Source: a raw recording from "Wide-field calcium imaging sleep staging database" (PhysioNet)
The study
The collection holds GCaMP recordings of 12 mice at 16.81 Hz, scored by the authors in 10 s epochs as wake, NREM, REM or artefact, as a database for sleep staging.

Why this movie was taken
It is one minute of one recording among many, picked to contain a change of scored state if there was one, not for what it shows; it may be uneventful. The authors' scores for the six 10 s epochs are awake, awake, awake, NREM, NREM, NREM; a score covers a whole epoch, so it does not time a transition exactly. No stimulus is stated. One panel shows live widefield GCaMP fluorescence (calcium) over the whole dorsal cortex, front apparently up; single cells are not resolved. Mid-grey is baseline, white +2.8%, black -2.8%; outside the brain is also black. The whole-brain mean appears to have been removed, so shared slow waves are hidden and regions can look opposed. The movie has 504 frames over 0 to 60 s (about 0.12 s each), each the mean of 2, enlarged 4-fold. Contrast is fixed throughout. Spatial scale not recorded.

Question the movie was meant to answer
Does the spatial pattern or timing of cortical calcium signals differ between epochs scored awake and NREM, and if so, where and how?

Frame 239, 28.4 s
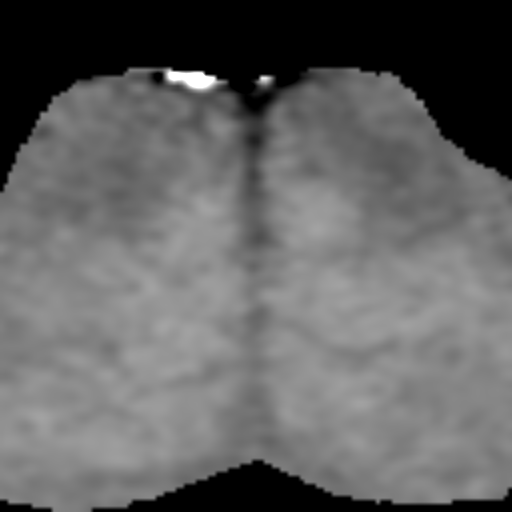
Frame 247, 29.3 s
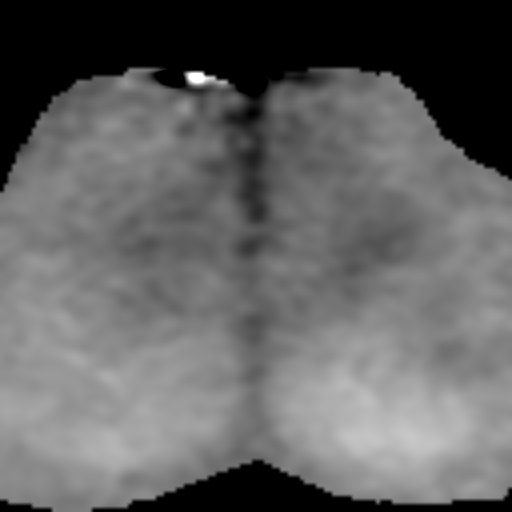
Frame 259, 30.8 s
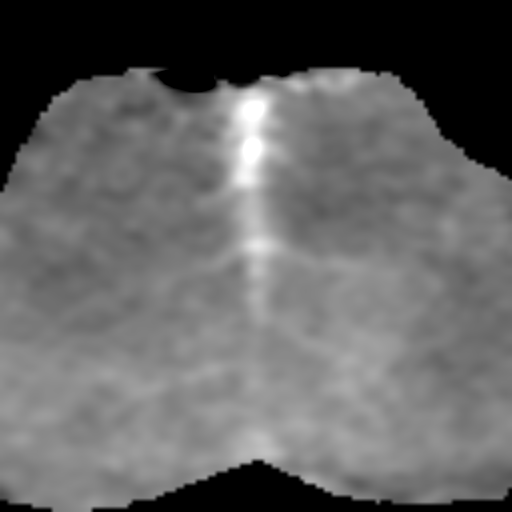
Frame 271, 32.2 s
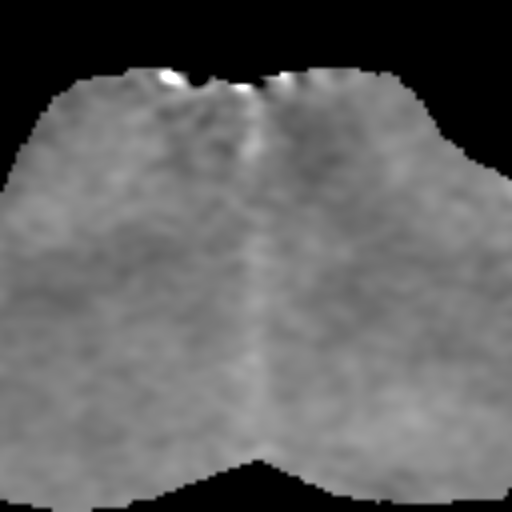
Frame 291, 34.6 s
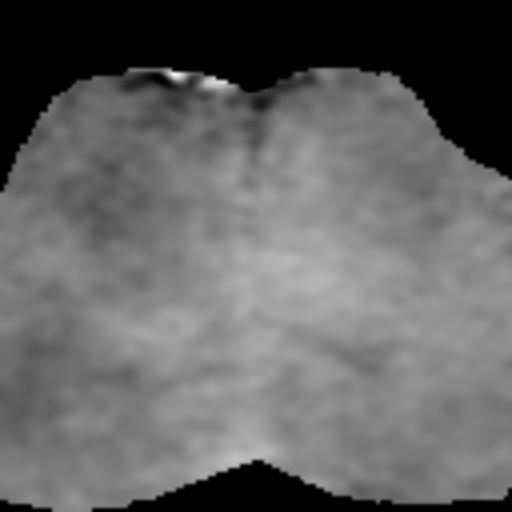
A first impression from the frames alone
In NREM-scored time, sinus brightening tends to follow large cortical calcium events by about 1.4 to 2 s; wake-scored events lack this. Seen: the visual burst at 29.3 s precedes the sinus peak at 30.8 s. The medial sensorimotor rise at 34.6 s precedes the peak at 36.0 s, the posterior-high map at 39.2 s precedes brightening at 40.8-41.8 s, the visual bursts at 47.7-48.2 s precede brightness at 49.6-50.6 s, and the central/posterior map at 51.1 s precedes 52.4-53.7 s. After the wake-scored events at 19.3 and 27.4 s the sinus stays dark or darkens. Known: blood responses lag cortical activity by about one to two seconds. Inference: the sinus could carry a neurovascular or venous-outflow response whose sign or size changes with state. My notes treated the brightening mainly as loosely paired with frontal lows, and this lag may organise it better. The sign is ambiguous. Less blood would brighten the sinus, but overcorrection for haemoglobin, if any correction was applied, could make a blood rise look bright. The pairing was made after viewing and events are frequent, so chance matching is a real risk.

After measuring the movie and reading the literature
Brain veins brighten seconds after cortex, asleep or awake
In some of these mouse brain movies the large midline vein tends to brighten one to two seconds after bursts of cortical activity, most likely because of blood, and this is not shown to be special to sleep.

The first reader proposed that the superior sagittal sinus brightens 1.4-2 s after large cortical calcium events in NREM-scored time and that wake events lack this. The second half did not survive testing, and the tests that would settle the cause (raw channels, the unsubtracted mean, movement) cannot be run here.

The lag is real in this minute: 6 of 6 detected NREM events were followed by a sinus rise (p=0.002), and the correlation peaks at 1.5 s, although the maximum over all lags is not exceptional (p=0.12). Elsewhere it is patchy: the NREM correlation repeats in 2 of 5 other movies and is absent in fc6 and Ms9.

The state contrast is unsupported. The largest pair begins at 29.3 s, in an epoch scored awake. In five movies with both states, 42 wake events show the rise (p=0.005), 33 NREM events show it (p=0.007), and the difference is not significant (p=0.21). Fc3 wake alone is weak, but so are its events.

What brightens is a venous pattern. Below 0.5 Hz the map draws the sinus and its side veins, with similar lines in two other mice, and side veins located in one run follow the sinus in others. The profile is one-signed, unlike sideways motion. Side veins lead the sinus by 0.36 s in 2 of 4 Ms8 runs and not in the other two; the posterior sinus is late in 3 of 4 and in Ms9 and Ms11. It is tempting to see blood travelling, but the confluence, further downstream, brightens before the posterior sinus, and the posterior delay shrinks without flank subtraction. I claim no travelling wave.

Mean removal could produce part of this. It makes a non-neural vessel an inverse copy of global activity and probably explains the fast, undelayed component. Side veins share the slow signal but not the fast one, which disfavours it as the whole cause; a mixture with blood remains possible and could distort apparent delays.

The sign is inferred. The lab published a 454/523 nm correction and veins gain oxygen during hyperaemia, so fresher venous blood or over-corrected volume could both look bright. Pressure or arousal effects on veins are untested.

The nearest paper opened, PMC7758068, already reports haemodynamics lagging activity by about 1.2 s in awake mice, with small lag changes and stronger coupling in sleep. Vessel contamination of fluorescence is also known. What is left is a modest new case: delayed vein signal visible inside processed GCaMP sleep movies, which matters mostly as a caution for midline readings.

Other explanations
(1) Mean-removal copy. The sinus has little neural signal, so subtracting the brain mean can make it an inverse copy of global activity, dark at events and bright afterwards. For: frame mean nearly constant (s.d. 0.48 grey); fast band has zero anterior-posterior lag (r 0.71) and a diffuse map; sinus at -1.68% at 29.3 s. Against, for the slow part: side veins do not share the fast signal (r -0.25, -0.21, -0.08) but do share the slow one; flank subtraction keeps the rise; cancelling the fast common part leaves a side-to-posterior peak at 2.14, 2.50 and 1.43 s in fc3, fc4, fc1, not zero lag. That test is weak: it also gives negative zero-lag r (-0.63, -0.54, -0.32), 2.50 s is the edge of the window, and fc6 fails it. Two zero-lag sources mixed in different proportions can mimic spatial lags, so this is not excluded. About 0.25 as main cause.
(2) Motion or focus. Rim activity does not follow the sinus (r 0.09; 0.06 for absolute change; 1.23 at 29-31 s against 1.08 overall). Axial motion not measured. About 0.05.
(3) Chance. Lag in fc3 NREM p=0.002 by events but p=0.12 by maximum over lags; pooled five-movie p about 0.005-0.007 in each state. Chance is enough for the apparent wake/NREM contrast, helped by smaller wake events (0.31 against 0.36).
(4) Arousal, pressure or movement driving both cortex and large veins: locomotion lowers haemoglobin early in draining veins (PMC11931294), which would also brighten a vein. Untested; about 0.25 as a contributor within the venous account.

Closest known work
Nearest: PMC7758068 (opened, passages): mice, wake/NREM/REM; haemodynamics lag multi-unit activity by 1.16 s in awake rest, lag differs by a few hundred ms between states, peak correlation in NREM nearly double (0.44 against 0.24). Same: the lag and its presence in wake and sleep. Differs: reflectance over vibrissa cortex, no GCaMP; the word search returned no passage about the sinus. Left as new: only that a processed, mean-removed GCaMP sleep recording still shows such a delayed signal in the sinus and side veins.
PMC5648115 (opened, passages): same lab, GCaMP6, 454 nm with 523 nm ratiometric correction and global signal regression. Likely pipeline; awake/anaesthetised, not sleep.
PMC5003860 (opened, passages): veins lose HbR as oxygenated blood washes in, with little dilation. Same proposed mechanism; not a sleep GCaMP result.
PMC11931294 (opened, passages): early haemoglobin decrease in draining veins at locomotion. Same vessel class; different trigger and signal.
PMC12119086 (opened, passages): vessels modulate inert GFP fluorescence, sagittal sinus suspected as occluder. Same contamination; no cortex-to-sinus lag by state.

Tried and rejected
Repeated frames: no near-identical consecutive frames. The movie is still a one-minute excerpt, two-frame averaged (0.12 s resolution, too coarse to distort a 1.5 s lag) and mean-removed; removal can create the dark-then-bright sinus, as set out under rivals. Epoch scores cannot place the transition, so events near 30 s have uncertain state. Lateral motion: rejected. Sinus level as NREM marker: rejected. Wake/NREM difference: no support. Simple venous transit along the sinus: proposed in my first draft, then withdrawn because the confluence leads the posterior sinus. Side vein lead was 0.36 s in fc3/fc4 but in fc1 +0.24 s NREM and -0.24 s wake, and in fc6 +0.12 and -0.12 s. Ms11 wake has a strong correlation at the opposite lag (0.56 at -1.4 s, -0.52 at +0.8 s), perhaps from its slow sinus oscillation. Ms11 wake event-triggered change is negative (-0.19%, n=5). fc4 NREM events alone are not significant (p=0.25, 4 of 7 positive). fc3 NREM correlation also has a minimum of -0.50 at -5.0 s, beyond its null, so slow periodicity contributes. Leave-one-epoch-out ranges are stability checks, not confidence intervals.

